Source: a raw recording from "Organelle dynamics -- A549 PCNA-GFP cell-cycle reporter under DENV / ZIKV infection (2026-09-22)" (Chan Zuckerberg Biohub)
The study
Live A549 human lung adenocarcinoma cells with PCNA tagged with GFP at its own gene, a reporter of DNA replication foci and so of S phase, were left uninfected or infected with dengue or Zika virus (MOI 5). They were imaged in 3D on the mantis label-free and light-sheet microscope. 28 fields were filmed per condition, one well each.

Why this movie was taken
It is one field of the uninfected control, well C2, for comparison with wells C3 (dengue) and C4 (Zika). Nobody chose it for what it shows. Left panel: PCNA-GFP fluorescence (white), as a projection that may not span the cells' whole depth, reduced in size, with fixed contrast and gamma 0.55; the brightest parts can saturate. Right panel: label-free phase of the same field, one plane. There are 91 frames, 30 min apart, from 3 h to 48 h after the other wells were infected; 0.227 µm per pixel. No correction for bleaching, drift or focus was added. No channel reports infection, and the virtual-stain channels are not shown. Fields of one well can overlap, so they are not independent replicates.

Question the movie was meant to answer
Without virus, how do the PCNA-GFP signal and the cells' appearance in phase behave over these 45 h?

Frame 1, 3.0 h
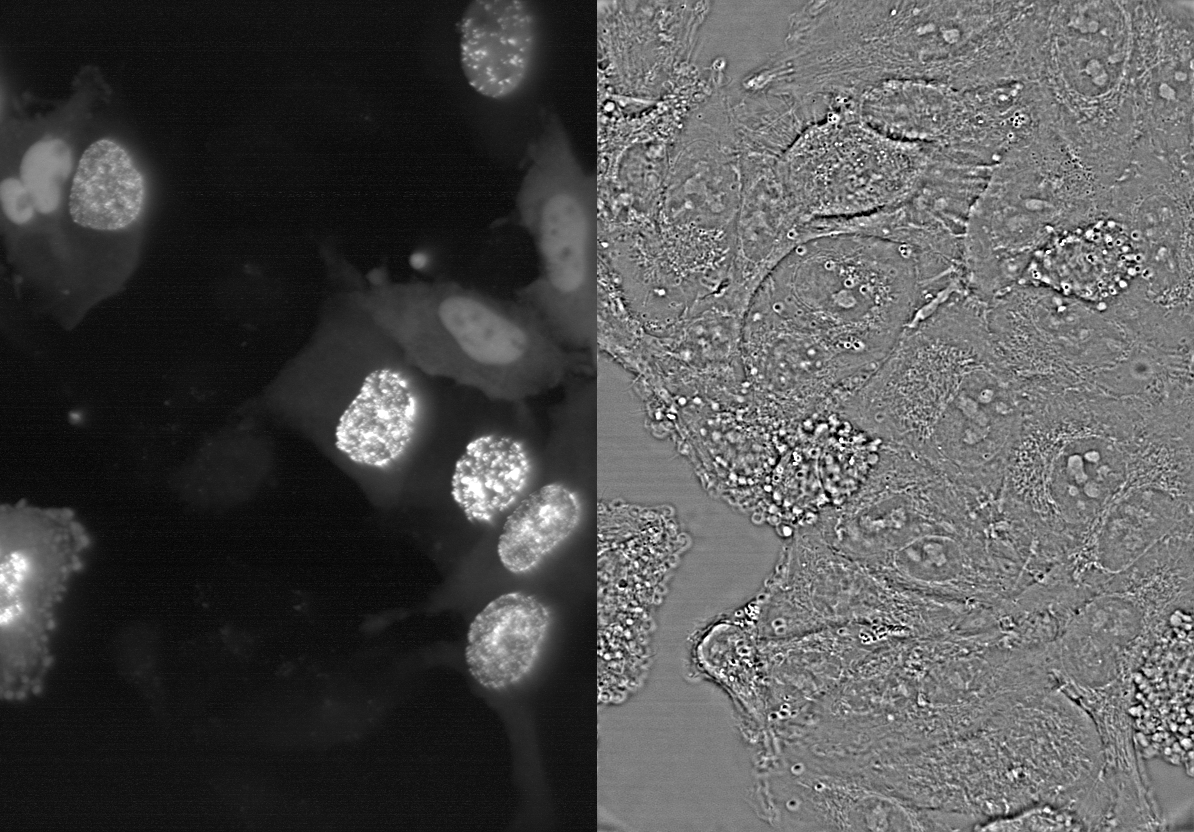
These A549 cells form a lung epithelial sheet in which PCNA, the sliding clamp that tethers DNA polymerases, carries GFP at its own gene. In cycling cells generally, PCNA is spread through the nucleoplasm in G1 and G2 and gathers at replication sites in S phase: many fine foci early, then perinuclear and perinucleolar ones, then a few large ones over late-replicating heterochromatin. This uninfected well shows how that cycle, and cell shape and survival, run without dengue or Zika.

The population is unsynchronised. At least six nuclei are replicating DNA. One at upper left has fine, dense foci, suggesting earlier S phase, while two in the central group have coarser, brighter clusters, probably mid to late, although saturation blurs the staging. Two spindle-shaped cells hold smooth nuclear PCNA with dark nucleoli and some cytoplasmic signal, so they are outside S phase; one frame cannot separate G1 from G2.

Many spread cells with clear nuclei and nucleoli in phase have almost no GFP. They may be quiescent with little PCNA, or lack a working tag. Phase also shows a nearly continuous sheet with open edges, and several compact cells packed with granules or vesicles. One at the left margin still holds bright nuclear PCNA; those cells may be stressed, but texture alone does not show death.

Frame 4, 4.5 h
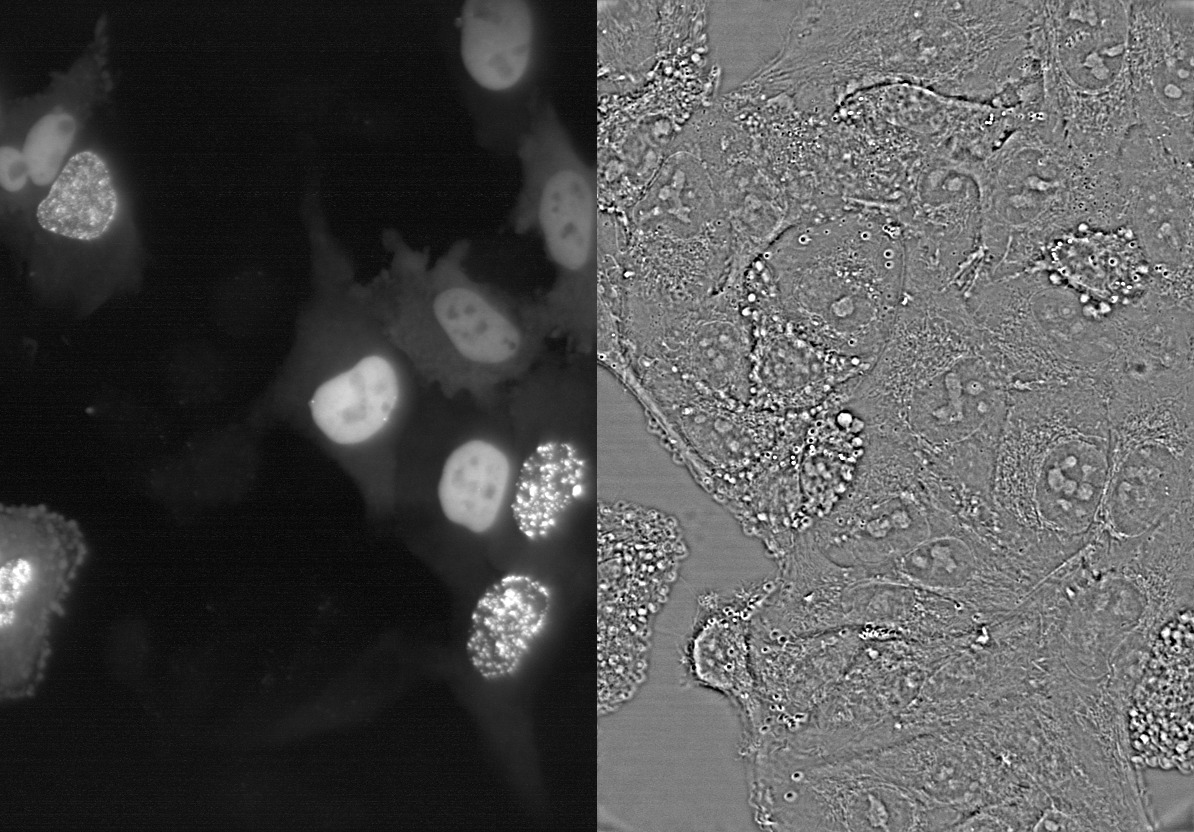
Three cells finish replicating their DNA in this interval, each letting PCNA go from its replication sites back into the nucleoplasm. The top nucleus loses nearly all its sparse foci by 3.5 h. In the upper-middle cell of the central group, dense clusters thin to scattered large spots at 4.0 h and are nearly gone by 4.5 h; its neighbour does the same half an hour earlier. This confirms their late-S staging. The nuclei stay bright, with dark nucleoli, so PCNA is redistributed rather than lost, probably unloaded by ATAD5-RFC as the last replicons finish. They should now be in G2.

The two lower central nuclei follow: fine, perinucleolar-rich patterns break into coarser, separate clusters, as replication shifts toward later-replicating chromatin. The upper-left nucleus keeps its fine foci, and the smooth spindle-shaped cells stay outside S phase.

In phase, cells shift and extend protrusions, but the replicating cells remain flat and none visibly divides.

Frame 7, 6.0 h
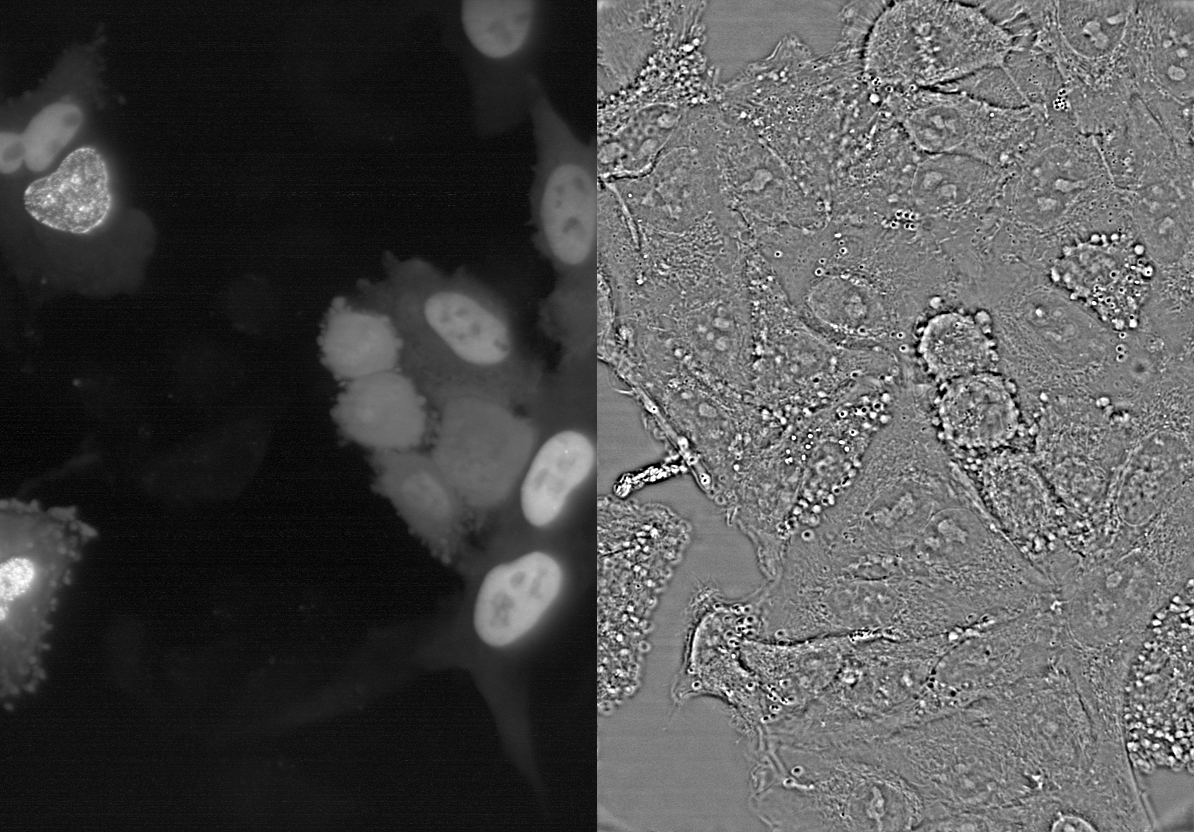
Two of the cells that had just finished S phase go through mitosis. In the left one of the lower pair, the dark nucleoli have almost faded by 5.0 h, as expected of prophase. By 5.5 h both cells are round and PCNA fills each one, because the nuclear envelope has broken down; the dimmer signal is dilution, not loss. By 6.0 h each has become two blebbing daughters, and one lower daughter is already concentrating PCNA in its re-forming nucleus. Only about 1 to 2 h separates the last foci from rounding, a short G2 compared with the several hours common in human lines.

The two lower right nuclei drop nearly all their foci by 5.0 h and are almost smooth by 6.0 h, entering G2. The upper-left nucleus still replicates, with more signal at its rim, perhaps nearing mid S.

At the top, a GFP-poor cell rounds up with what looks like a metaphase plate, so at least some dim cells probably cycle with an untagged PCNA rather than being quiescent.

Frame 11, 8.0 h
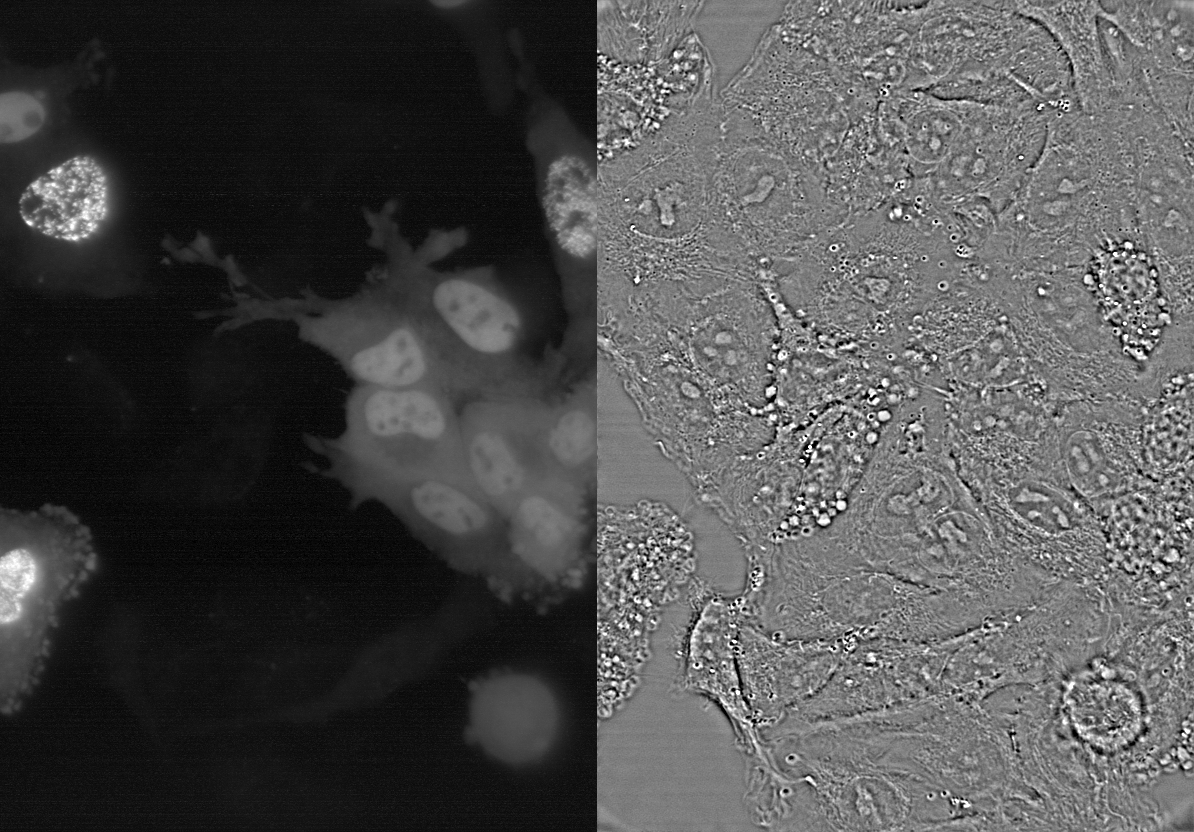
The two lower right cells that had left S phase now enter mitosis. The upper is round with PCNA throughout by 7.0 h, splits by 7.5 h, and has two daughters re-forming nuclei by 8.0 h. The other keeps a smooth nucleus until 7.5 h, then is round with its PCNA dispersed at 8.0 h. From last clear foci to rounding takes roughly 2 to 3 h, so G2 is still short but varies.

The four earlier daughters flatten and extend ragged protrusions. Their nuclei are visible by 6.5 h and hold progressively more PCNA than the cytoplasm, with dark nucleoli, as expected if rebuilt nuclear pores re-import it. They have no foci, so they are in early G1.

The smooth, spindle-shaped cell at the right edge forms foci by 6.5 h and more by 8.0 h: it was in G1 and has begun replicating. The upper-left nucleus shifts to coarser, separate clusters, probably mid S. The GFP-poor metaphase cell is flat again by 6.5 h, consistent with division, though I cannot identify its daughters.

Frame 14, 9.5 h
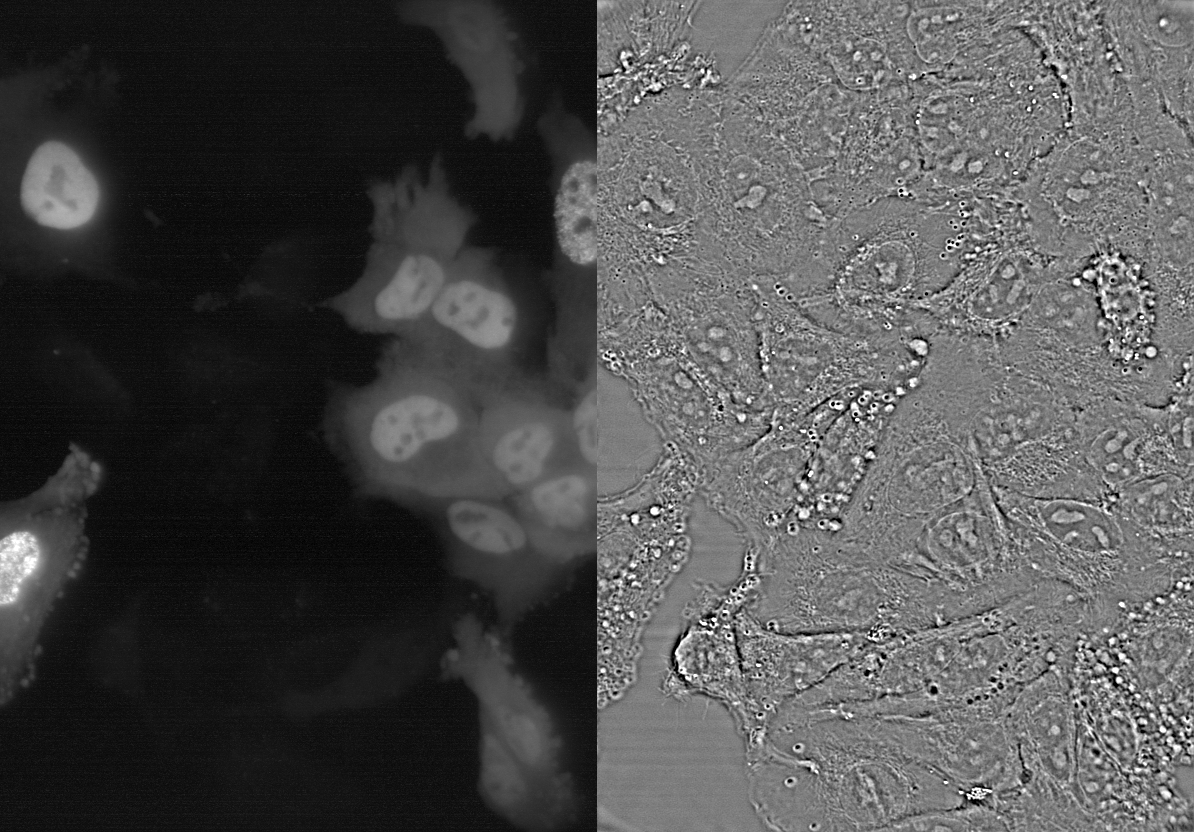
The upper-left cell finishes replicating its DNA. Its PCNA gathers into fewer, larger clusters at 8.5 h and is nearly smooth by 9.0 h, with only one or two small spots left. By 9.5 h the nucleus is evenly filled around dark nucleoli, so the cell should be in G2. Its foci lasted at least 5.5 h within this movie, a lower limit because S phase began before filming.

The rounded lower-right cell becomes elongated and lobed at 8.5 h, then spreads with faint nuclear PCNA returning, consistent with mitotic exit, though overlap hides the two daughters. At the top edge a cell is round at 9.0 h and elongated with diffuse PCNA by 9.5 h, perhaps also dividing.

The earlier daughters stay free of foci, in G1; one withdraws its long protrusion as it moves toward its neighbour. The right-edge nucleus keeps replicating. The granular left-margin cell has a speckled bright nucleus and extends a new protrusion, so its granularity does not mean it is dying.

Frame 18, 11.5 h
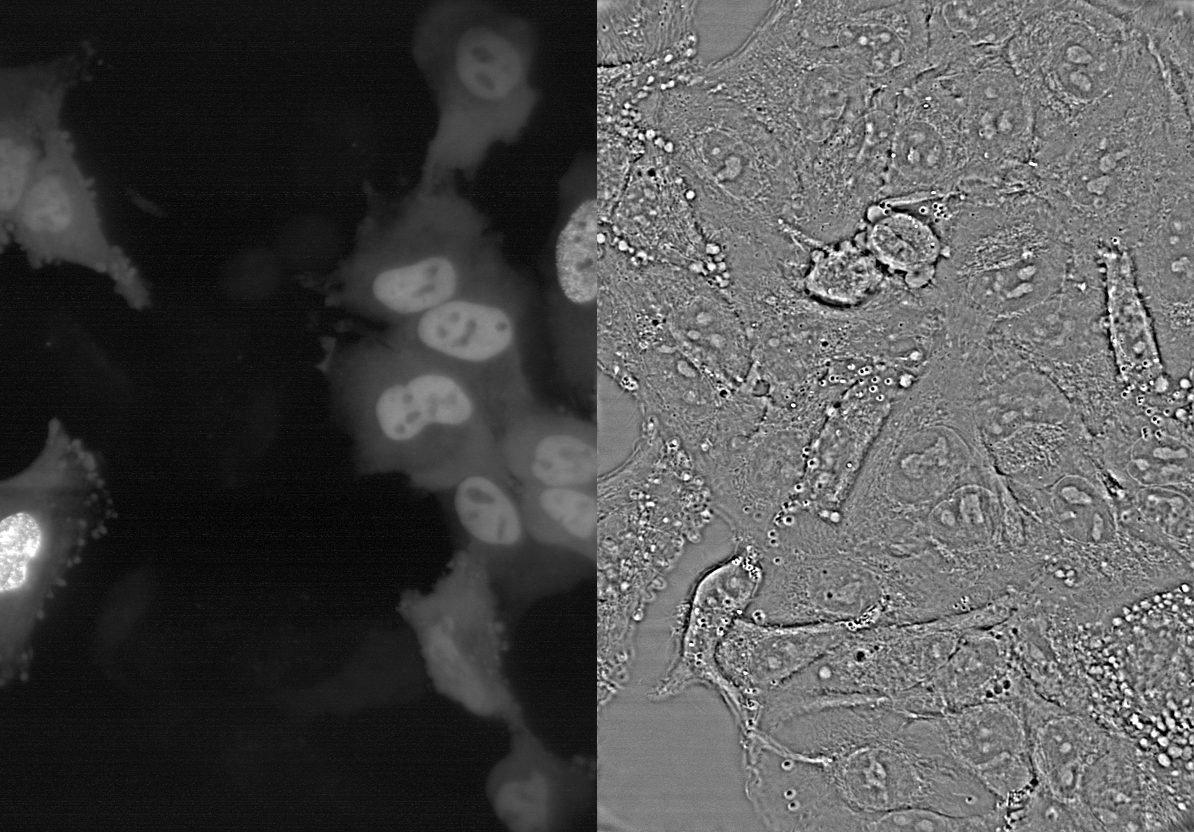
The upper-left cell goes through mitosis soon after finishing S phase. Its nucleus stays smooth through 10.0 h; by 10.5 h the cell has contracted on retraction fibres and PCNA fills it evenly, so the nuclear envelope has broken down. Two blebbing daughters appear by 11.0 h and are already flattening at 11.5 h, with PCNA starting to return to their nuclei. Its G2 lasted only about 1 to 1.5 h, again short.

A GFP-poor cell in the upper middle is a round ball in phase at 11.0 h and two daughters at 11.5 h, with barely any PCNA-GFP. This strengthens the earlier inference: some dim cells do cycle, so quiescence cannot explain their weak signal, and poor tagging probably does.

The lower-right pair separates into two cells, confirming that division, and the top cell regains a clear nucleus, consistent with recent mitotic exit. The oldest daughters remain without foci, so G1 exceeds 5 h. The right-edge nucleus has replicated for at least 5 h.

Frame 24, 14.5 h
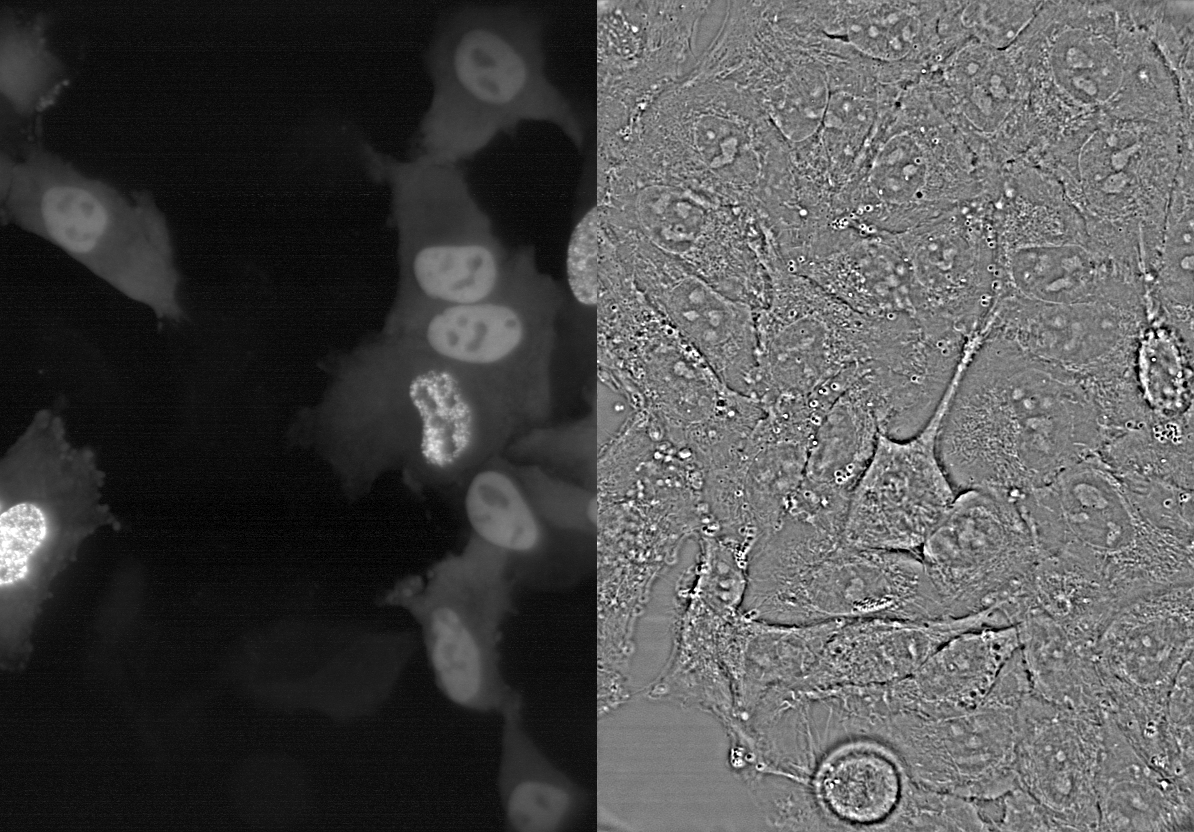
One of the central daughter cells passes from G1 into S phase. Its kidney-shaped nucleus is smooth until 13.0 h, carries fine foci throughout by 13.5 h and has bright, dense ones by 14.0 h, as PCNA is loaded at newly fired origins, probably by RFC. If it is one of the four daughters born around 6.0 h, its G1 lasted about 7 to 7.5 h. The two nuclei just above it stay smooth, so neighbouring cells do not start replication together.

The upper-left daughters move apart, and the one still in clear view builds up nuclear PCNA around dark nucleoli. The lower central cell likewise regains a distinct nucleus, consistent with re-import in early G1. The right-edge nucleus still has foci, so its S phase has lasted at least 8 h.

The GFP-poor daughters flatten by 12.5 h. Another very dim cell, at the bottom, contracts at 14.0 h and is a sphere at 14.5 h, probably entering mitosis.

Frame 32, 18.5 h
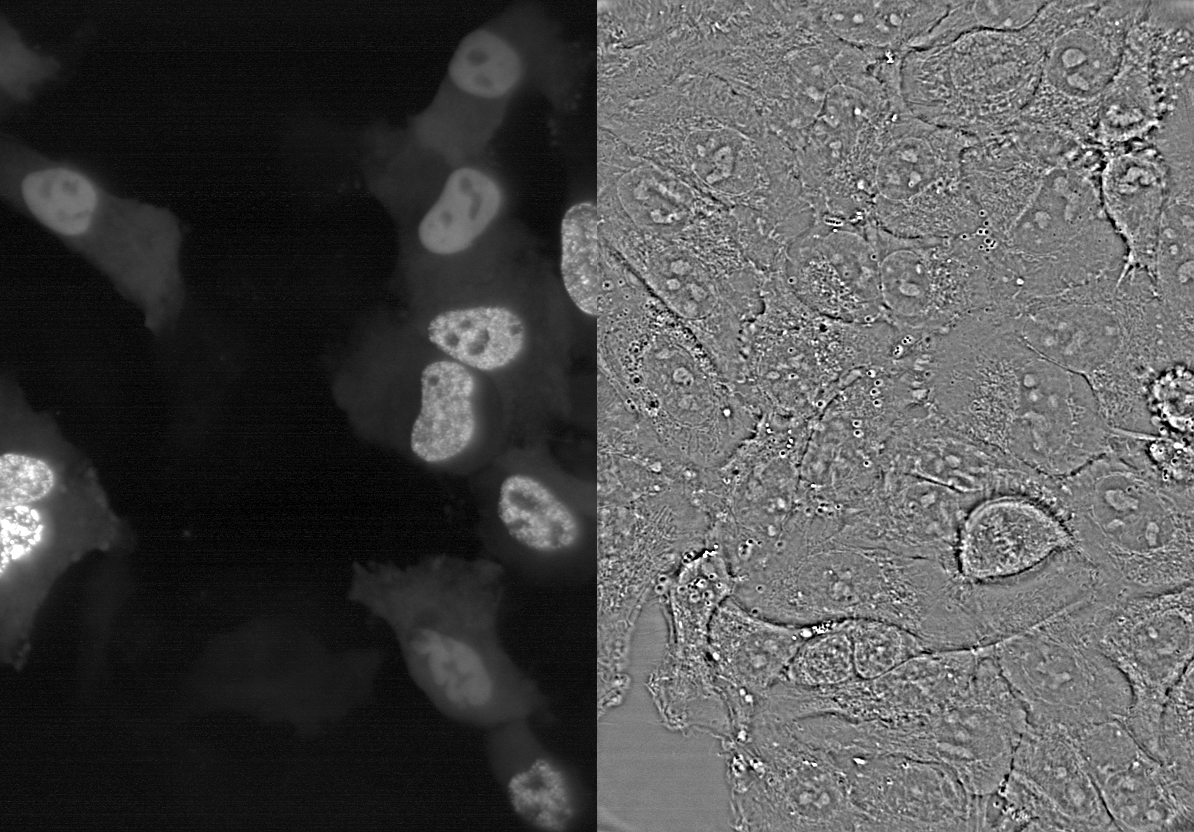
Three more cells cross from G1 into S phase, loading diffuse PCNA onto newly active replication sites. The middle central nucleus, smooth at 15.0 h, is faintly speckled at 15.5 h and densely punctate at 16.0 h. It belongs to the spindle-shaped cell that has been smooth since 3.0 h, not to a newborn, so its G1 lasted at least 12 h. The nucleus to the lower right of the kidney-shaped one and the nucleus at the bottom edge both gain foci between 17.0 and 17.5 h. If they are the daughters born near 6.0 and 8.5 h, their G1 lasted about 11.5 and 9 h. The uppermost central nucleus stays smooth although its sister, the kidney-shaped nucleus, began after 7.5 h, so even sisters do not keep time together; each cell probably commits by its own CDK2 activity rather than a shared cue.

In the kidney-shaped nucleus, strong contrasting foci give way to a finer, more even speckle as the nucleus enlarges, suggesting replication spreads to many more sites within early S. The right-edge nucleus still replicates after at least 12 h, a long S phase.

GFP-poor cells keep cycling: the bottom sphere divides by 15.0 h and another cell at 17.0 h. A granular cell at the right margin rounds into clumps, possibly dying.

